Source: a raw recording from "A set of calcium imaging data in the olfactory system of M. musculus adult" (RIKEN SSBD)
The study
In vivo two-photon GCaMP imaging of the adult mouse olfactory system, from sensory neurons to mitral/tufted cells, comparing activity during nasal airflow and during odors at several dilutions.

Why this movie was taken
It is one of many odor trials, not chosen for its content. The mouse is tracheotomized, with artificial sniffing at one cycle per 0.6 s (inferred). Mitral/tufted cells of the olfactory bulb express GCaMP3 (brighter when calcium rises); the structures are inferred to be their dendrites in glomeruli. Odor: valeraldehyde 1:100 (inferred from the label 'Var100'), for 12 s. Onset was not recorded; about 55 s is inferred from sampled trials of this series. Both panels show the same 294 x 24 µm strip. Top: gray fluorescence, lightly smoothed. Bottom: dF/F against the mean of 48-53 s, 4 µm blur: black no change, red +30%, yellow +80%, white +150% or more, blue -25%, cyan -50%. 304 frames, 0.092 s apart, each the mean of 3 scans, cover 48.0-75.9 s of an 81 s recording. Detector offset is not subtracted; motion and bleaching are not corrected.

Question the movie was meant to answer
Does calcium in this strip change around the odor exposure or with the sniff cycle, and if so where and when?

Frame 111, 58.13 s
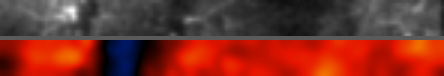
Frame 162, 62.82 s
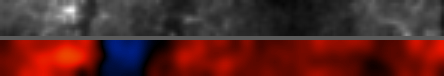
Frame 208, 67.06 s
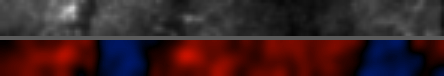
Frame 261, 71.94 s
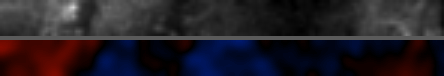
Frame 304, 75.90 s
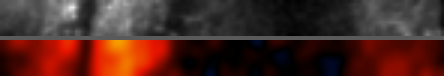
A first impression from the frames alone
After odor, the amplified sniff response has the spatial pattern of the pre-odor airflow response, not of the odor response. Seen: during odor (for example 58.31, 60.71 and 63.10 s) the brightest-spot neuropil is hottest in one round focus. From 68.72 to 73.51 s it is hottest along a slanted band, which resembles the slanted rise at the pre-odor peak of 48.28 s. At the far end, an outer patch stays hottest during odor. After odor (68.72, 71.11 s) the hottest part lies along the lower curved process, as at 48.37 and 51.96 s. The middle neuropil was still driven late in the odor, yet shows almost no post-odor response. Inference: lingering valeraldehyde should preserve the odor pattern, including the middle. A larger version of the airflow pattern instead favours a raised gain of airflow-driven input, or release from inhibition. The notes left these options open; the pattern is evidence that separates them. The pattern match is by eye from a few frames, and lingering odor at a much lower concentration could recruit a different pattern.

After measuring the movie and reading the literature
After-odor pattern matches plain air at one patch
In four repeats from one mouse olfactory bulb field, one patch that pulsed with each artificial sniff returned after an odor to roughly the spatial pattern it had in plain air, but this followed the patch's bright structures in part and cannot show whether leftover odor or a changed circuit caused the pulsing.

What caused the after-odor pulsing cannot be settled here: no dilutions, blank, odor monitor or sniff trace were available, and all four movies show one field.

The strip probably crosses several glomeruli. Plain airflow makes some pulse with each artificial sniff. The first reader proposed that after-odor pulsing keeps the plain-air pattern, favouring raised gain or release from inhibition over lingering odor.

I decoded the dF/F colours and mapped the 0.6 s component. At the far end the observation holds for the raw sniff map: after motion correction, it matches the pre-odor map better than the late-odor map in 4 of 4 repeats (main .92 against .31; file 1 only .28 against -.11). Templates from other repeats agree in 12 of 12 post-odor windows, one a near tie. But pre- and post-odor maps both follow baseline brightness, and late-odor maps do not. With brightness removed, only main keeps a clear advantage, and only 2 of 4 beat a displaced-map null. The match may therefore reflect where the dendrites are bright. The tonic after-odor map is mixed.

At the brightest spot, the focus does widen into a slanted band in the mean map in 4 of 4, but the whole sniff map resembles both references (main .96 and .96). The middle does stop, nearly completely in 3 of 4.

'Amplified' is only regionally true. Sniff amplitude rises 1.6-2.2 times at the bright spot in 4 of 4, at the far end in 2 of 4, and not in main, where the change there is a tonic offset. This speaks against one uniform gain, not against glomerulus-specific gain.

Pulses come earlier after odor than before in 4 of 4 and drift back, but the unrecorded sniff clock could shift them all. Relative to the middle, the far end advances in 3 of 4, one marginal; relative to the bright spot it does not change in main or file 4. Timing thus weakens a pure gain account without excluding it.

The neighbouring patch stays quiet for 3-5 s after odor, then pulses strongly in 3 of 4. A sensitive glomerulus recovering as odor clears would do this, and non-monotonic mitral/tufted glomeruli are published. Yet clear late-odor suppression of that patch is seen only in 2 of 4. An odor-free OFF response, published for mouse glomeruli, remains open.

Lingering odor need not keep the odor pattern, so the spatial match does not separate the options. I favour glomerulus-specific recovery with falling odor at about 0.45. The probable source paper was not readable.

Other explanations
1. Odor-free OFF response / release from inhibition, about 0.30. For: published OFF responses in mouse mitral/tufted glomeruli (PMC13066794); B and D are active after odor having faded in it. Against: A is driven by late odor and active after it; B is delayed by seconds. Not excluded.
2. Raised gain of airflow input (first reader), about 0.15. For: far-end map; D-A timing is unchanged from pre in main and file 4. Against as a uniform gain: in files 2-4 A rises 1.7-2.2 times while C does not rise and D rises 1.0-1.2 times. A glomerulus-specific gain is not excluded; phase evidence against it is clock-independent in 3 of 4 only.
3. Shared brightness or anatomy makes the far-end maps alike, whatever the drive: explains much of the match in files 1-2 and part in main and file 4. It competes with the meaning of the match rather than with the activity.
4. Sniff-clock shift: could explain the common phase shift, and all of the timing in file 4; not the D-C change in files 1 and 3.
5. Motion, bleaching or focus, about 0.05 as sole cause: motion correction leaves the maps unchanged; axial focus is not testable.
6. Residual odor already in the pre-odor period: D pre amplitude .059/.099/.110/.118 and A .033/.047/.053/.065 rise over files, C stays .034-.039; the file order is inferred to be trial order and airflow sensitisation would look the same.

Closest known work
NEAREST OPENED: PMC13066794: mouse mitral/tufted glomerular GCaMP; OFF responses anticorrelate with ON responses and odor information lasts through the interval. Same: post-odor pattern differs from odor pattern. Differs: vectors across glomeruli; passages read do not compare with a pre-odor airflow map, pattern inside a patch, or sniff phase. Left as new: only the within-patch comparison with plain airflow, in one field, confounded with brightness.
PMC11908152 (opened): non-monotonic concentration responses, stronger in sensitive glomeruli; no post-odor result in passages read.
PMC13116878 (opened): glomerulus-specific basal and airflow-driven activity.
PMC4672005 (opened): mitral/tufted timing depends on concentration and adaptation.
PMC6325545 (opened): timing and sniff dynamics.
PMC9352350, PMC7335155 (opened): no match in passages read.
PMC3761593 (odor afterimage): not in the open collection.
PMC4585128: not opened, abstract only; habituation of later odor responses.

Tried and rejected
Peak dF/F maps as the finding specified: mix tonic and sniff parts; far end pre-post -.51/.62/.65/.49 against late-post .62/.43/.21/.31, so file 1 goes the other way. Whole-strip sniff-map correlation favours pre (.91/.92/.78/.74 against .41/.42/.46/.38) but reflects differences between regions. Within-region maps of B are inconsistent and of C do not discriminate (file 1 favours late). Onset map as stand-in for dilute odor: not a valid control. Brightness-partialled and rolled-map tests weakened the match. Absolute phase as proof: rejected because the clock is unrecorded. D-A phase: no change in main and file 4.
PROCESSING: all windows share the 48-53 s baseline, 4 um blur and 3-scan averaging. Blur leaves few independent pixels at the far end, so correlations look stronger than they are. The unsubtracted detector offset favours bright pixels in every window; late maps do not follow brightness, so it cannot alone create the difference, but it can inflate pre-post likeness. The excerpt ends at 75.9 s, so full recovery is not seen.

